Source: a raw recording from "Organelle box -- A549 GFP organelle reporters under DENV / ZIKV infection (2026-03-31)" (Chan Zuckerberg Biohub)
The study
Live A549 human lung adenocarcinoma cells, each well carrying one GFP-tagged organelle marker, were imaged every 6 h on a spinning-disk confocal. Conditions were two uninfected replicate wells, one Dengue-virus well and one Zika-virus well. The collection allows organelles and cell shape to be compared with and without infection.

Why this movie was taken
It is an uninfected control field from well A6, one of 17 control fields with this marker (wells A6 and B6); no virus was added. Left: GFP-tagged RAB11A, which marks recycling endosomes, as a maximum projection that may not span the cells' whole depth. Right: label-free phase of the same field, one plane, reconstructed from brightfield. Scale 0.352 µm per pixel. Only 4 frames, at 0, 6, 12 and 18 h after the first; in infected wells filming began a few hours after virus addition. Cells can move, divide or detach unseen between frames. Fluorescence is reduced in size and shown at gamma 0.7 with fixed contrast; the brightest parts can saturate. Bleaching, drift and focus are uncorrected. Nobody chose this field for what it shows. Fields of one well may overlap and are not independent replicates.

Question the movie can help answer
What do RAB11A signal, cell shape and cell number do over 18 h without virus, as a baseline for the infected wells?

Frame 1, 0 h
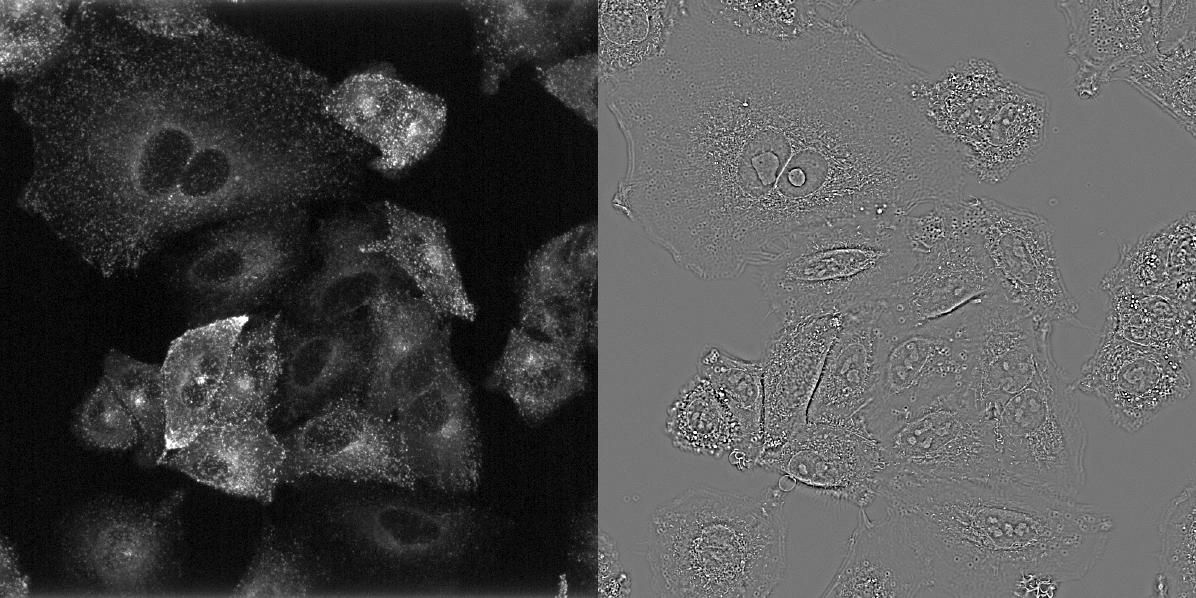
These are A549 lung adenocarcinoma cells carrying GFP-RAB11A, a small GTPase that cycles between cytosol and the membranes of recycling endosomes. In other cells, RAB11A vesicles gather around the centrosome and travel along microtubules and actin to return receptors and integrins to the plasma membrane, supporting adhesion and spreading. Flaviviruses rebuild host membranes, so this virus-free field asks how much the compartment, cell shape and cell number vary on their own over 18 h.

At the start, the cells form subconfluent islands with bare substrate to spread into. Many show the expected two-part organisation: a compact cluster beside the nucleus, probably pericentriolar, and scattered puncta reaching the periphery. Puncta crowd the tips of the tapered cell in the close-up, which suggests delivery toward its edges, though one frame cannot show direction. Signal differs severalfold between neighbours, probably from uneven expression and cell thickness; the dim cells look more diffuse, with dark nuclei.

One huge, flat cell holds two closely apposed nuclei and sparse, widely dispersed puncta. It probably arose by failed cytokinesis or fusion before filming, so multinucleation and dispersed endosomes already exist here without virus. Phase shows mostly attached, spread cells, with a few compact, granular ones.

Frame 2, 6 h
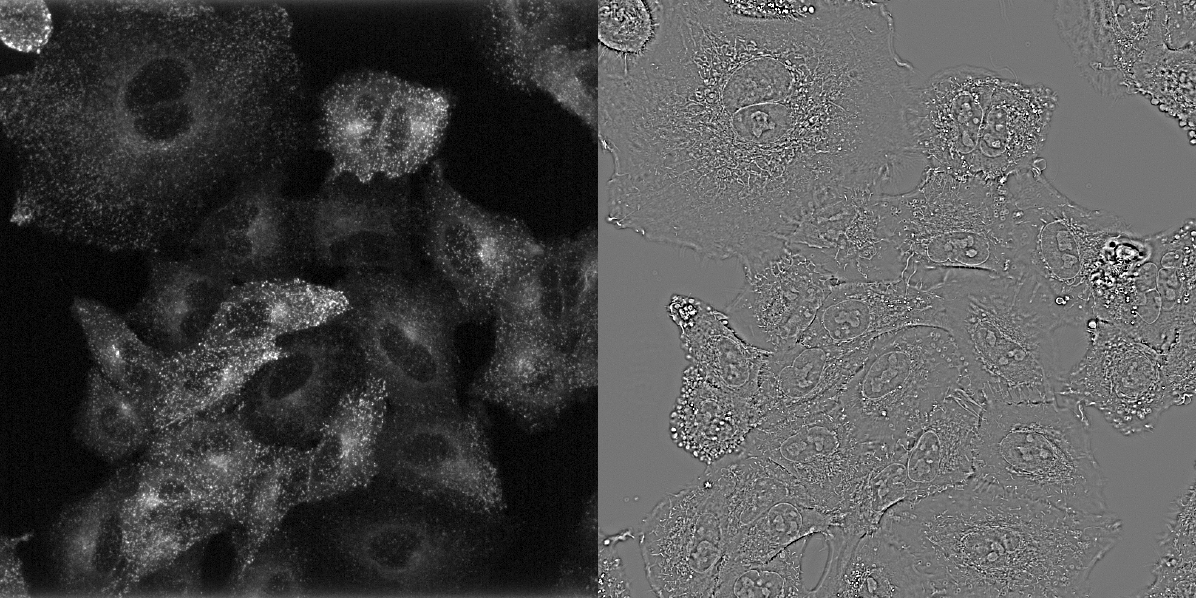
Over these 6 h the island reorganises as cells migrate and spread: bare substrate falls from about 23% to 15% of the field, and the island makes its first contact with the neighbouring group on the right. More cell bodies now fill the centre and lower part of the field (about 30 visible nuclei, from 25). Migration and division could both contribute.

A cell in the top corner is very probably in mitosis. It has rounded up on taut retraction fibres, its nuclear outline is no longer visible, and its RAB11A has left the flat interphase pattern, with bright puncta lining the rim. In other mammalian cells RAB11 endosomes move to the spindle and its poles in mitosis (PMC4756281); the field edge cuts this cell, so poles cannot be judged. Loosening adhesion alone is less likely.

Elsewhere RAB11A keeps its two-part layout while cells change shape. In the elongated bright cell, a compact cluster lies between nucleus and tapered tip, and puncta crowd that tip. This fits a centrosome-based recycling hub facing a protrusion, although directed delivery remains a guess. The brightest cell from 0 h cannot be traced securely, so its apparent dimming is not evidence of RAB11A loss.

The giant cell keeps both nuclei and dispersed puncta, but the nuclear pair has turned, probably pulled by the cytoskeleton. A refractile clump with little matching RAB11A signal is probably a dying cell or its remains, so some loss may occur without virus.

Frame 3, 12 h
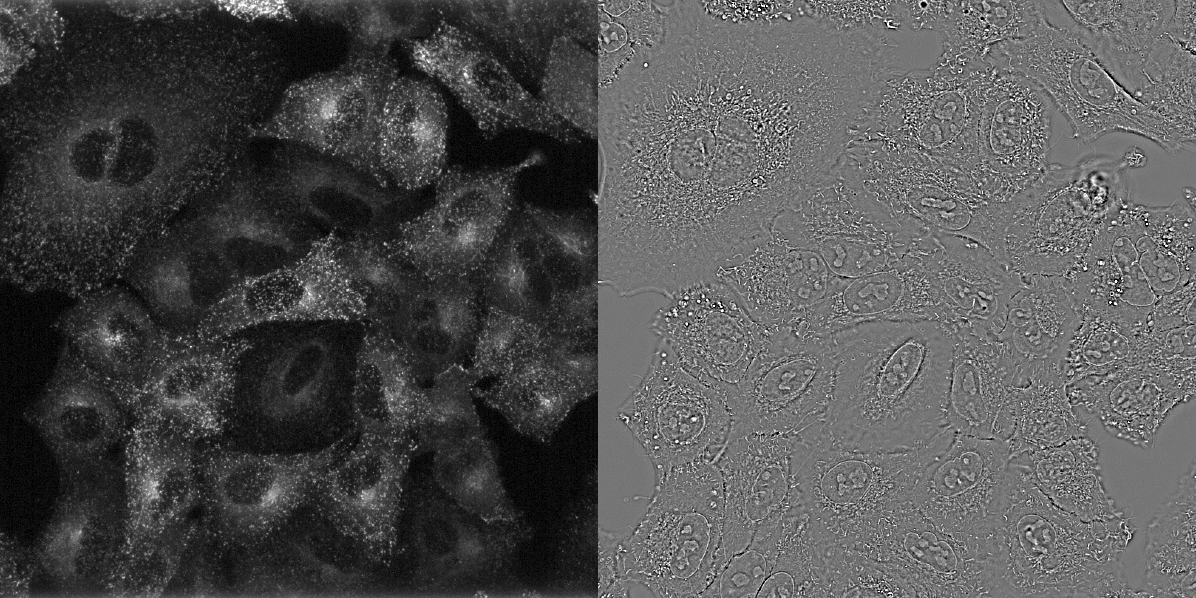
The cells keep spreading and packing together: bare substrate falls to about 5% of the field, and the island, already touching the giant cell and the group on its other side, now adjoins much of both borders. About 36 nuclei are visible, from 30. Division very probably contributes: where the corner cell had rounded, two flat cells now lie side by side, each with its own smaller nucleus and RAB11A puncta, as expected of daughters re-spreading after mitosis. Movement contributes too: a bright elongated cell has advanced into the upper gap, either from the corner group or from outside the view.

The compact pair above the island has flattened and its nuclei have moved apart, from about 11 to 24 µm, with RAB11A clusters still mostly on their outward-facing sides. They may be sisters, but both clusters were already present at 0 h, so any division came before filming.

The elongated bright cell has broadened; its cluster stays beside the nucleus, but its puncta are spread more evenly, so the tip enrichment was transient. In one dimmer cell, faint threads radiate from the cluster, probably tubules along microtubules. The giant cell's nuclei have turned again, now side by side. The refractile clump has moved roughly 27 µm, farther than the nearest nucleus, yet still overlies a neighbouring cell's edge. It is probably debris stuck to that cell or engulfed by it.

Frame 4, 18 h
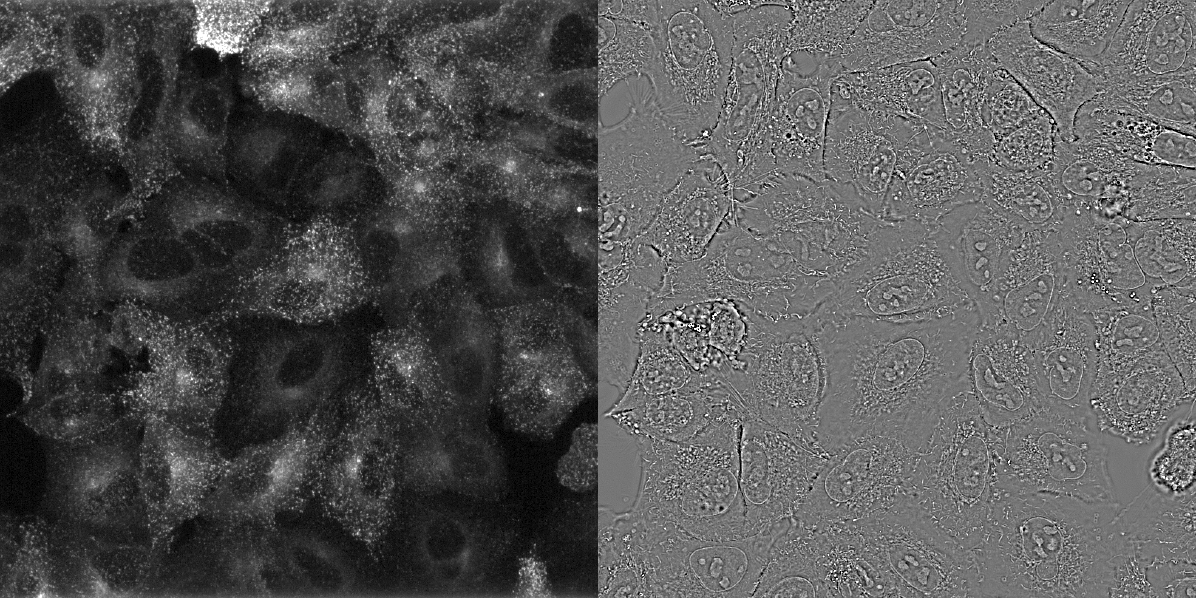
The cells have nearly closed the island into a sheet: only about 1% of the field is still clearly bare, mainly at the right and left edges. The tail that one cell extended into the upper gap is gone. About 49 nuclei are visible, from 36, partly because cells entered from above. Two similarly dim neighbours, each with its own nucleus, now lie where one dim cell was, probably sisters of an unseen division. The giant cell has been largely displaced toward the left edge, with its probable nuclear pair cut by that edge, so its sparse signal leaving the view is not RAB11A loss.

RAB11A remains clustered beside many nuclei with scattered puncta. Its signal over covered substrate is about 20% higher than at 12 h, partly because a very bright cell has pushed in at the upper edge; closer packing may add to this. The bright elongated cell has become polygonal, perhaps losing its front as neighbours surround it. The dim central cell stays dim and diffuse, so its low signal persists, probably reflecting expression.

A refractile mass on the left lies where granular edge cells were, with about half the RAB11A signal of its bright neighbour. It is probably a contracting or dying cell, or remains lying over others. A rounded, RAB11A-positive cell at the right edge could be mitotic or detaching. The uninfected baseline therefore includes crowding, reshaping and probably occasional death.

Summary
RAB11A marks recycling endosomes, which in other cells return receptors and integrins to the surface from a hub near the centrosome. Here many cells keep a cluster beside the nucleus plus scattered puncta in every frame, while the culture around them reorganises.

At 0 h the cells form islands with bare substrate between them; the main island already touches a giant binucleate cell. By 6 h it also contacts the group on the right, one elongated bright cell has a cluster on the side of its puncta-rich tip, and a corner cell has rounded on retraction fibres without a visible nuclear outline. By 12 h two flat cells with smaller nuclei lie where it was, very probably its daughters; the elongated cell has broadened with more even puncta, and a compact pair already present at 0 h has flattened and spread apart. By 18 h the cells form a nearly closed sheet. The giant cell keeps dispersed puncta through 12 h, then is largely displaced toward the left edge. Refractile masses from 6 h and at 18 h are probably dying cells or debris.

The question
The movie answers it partly. RAB11A layout is stable: clusters and puncta recur in all four frames, with large differences between cells. Signal over covered substrate changes by only about 5% through 12 h and is about 20% higher at 18 h, partly because a very bright cell enters. So there is no field-wide loss, but bleaching, focus, saturation, crowding and the projection prevent a firm trend. Cell shape changes from loosely packed and sometimes tapered to mostly flat and closely packed, as covered substrate rises from about 77 to 85, 95 and 99%. Visible nuclei, counted by eye and including cut ones, rise from about 25 to 30, 36 and 49. One division is very probable (corner cell, 6 to 12 h) and another likely by 18 h, but their share cannot be separated from entry. Loss is probable but occasional. Three other control fields, one from this well and two from the other, also filled in over 18 h, to between 78 and 100% covered, without losing signal per covered area. Final density therefore differs between control fields, and infected wells should be compared at matched density across all controls.

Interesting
1. The axis joining the giant cell's paired nuclei changes between 0, 6 and 12 h, while its RAB11A stays as dispersed puncta with a perinuclear haze and no single compact cluster. Cytoskeletal pulling on the nuclei and an enlarged or altered centrosome arrangement could explain this. The reorientation is clear; its direction and cause are not. Film every few minutes with centrosome, tubulin and DNA labels, then depolymerise microtubules.

2. RAB11A crowds one cell's tapered tip at 6 h, then spreads more evenly as neighbours surround it. Crowding may suppress a protruding front and redirect recycling. I am moderately sure of the redistribution, less so of its link to contact. Compare sparse and confluent cells using fast imaging and integrin-recycling assays.

3. A refractile clump lies beside or over living cells at 6 and 12 h, having moved roughly 27 µm between them, and a similar one remains nearby at 18 h. Airway epithelial cells can engulf dying cells (PMC7448217), but surface attachment fits equally well and identity across frames is uncertain. Test with a death dye, a pH-sensitive engulfment label and z-stacks. Such debris, like a rounded mitotic cell, could otherwise be counted as a viral effect.

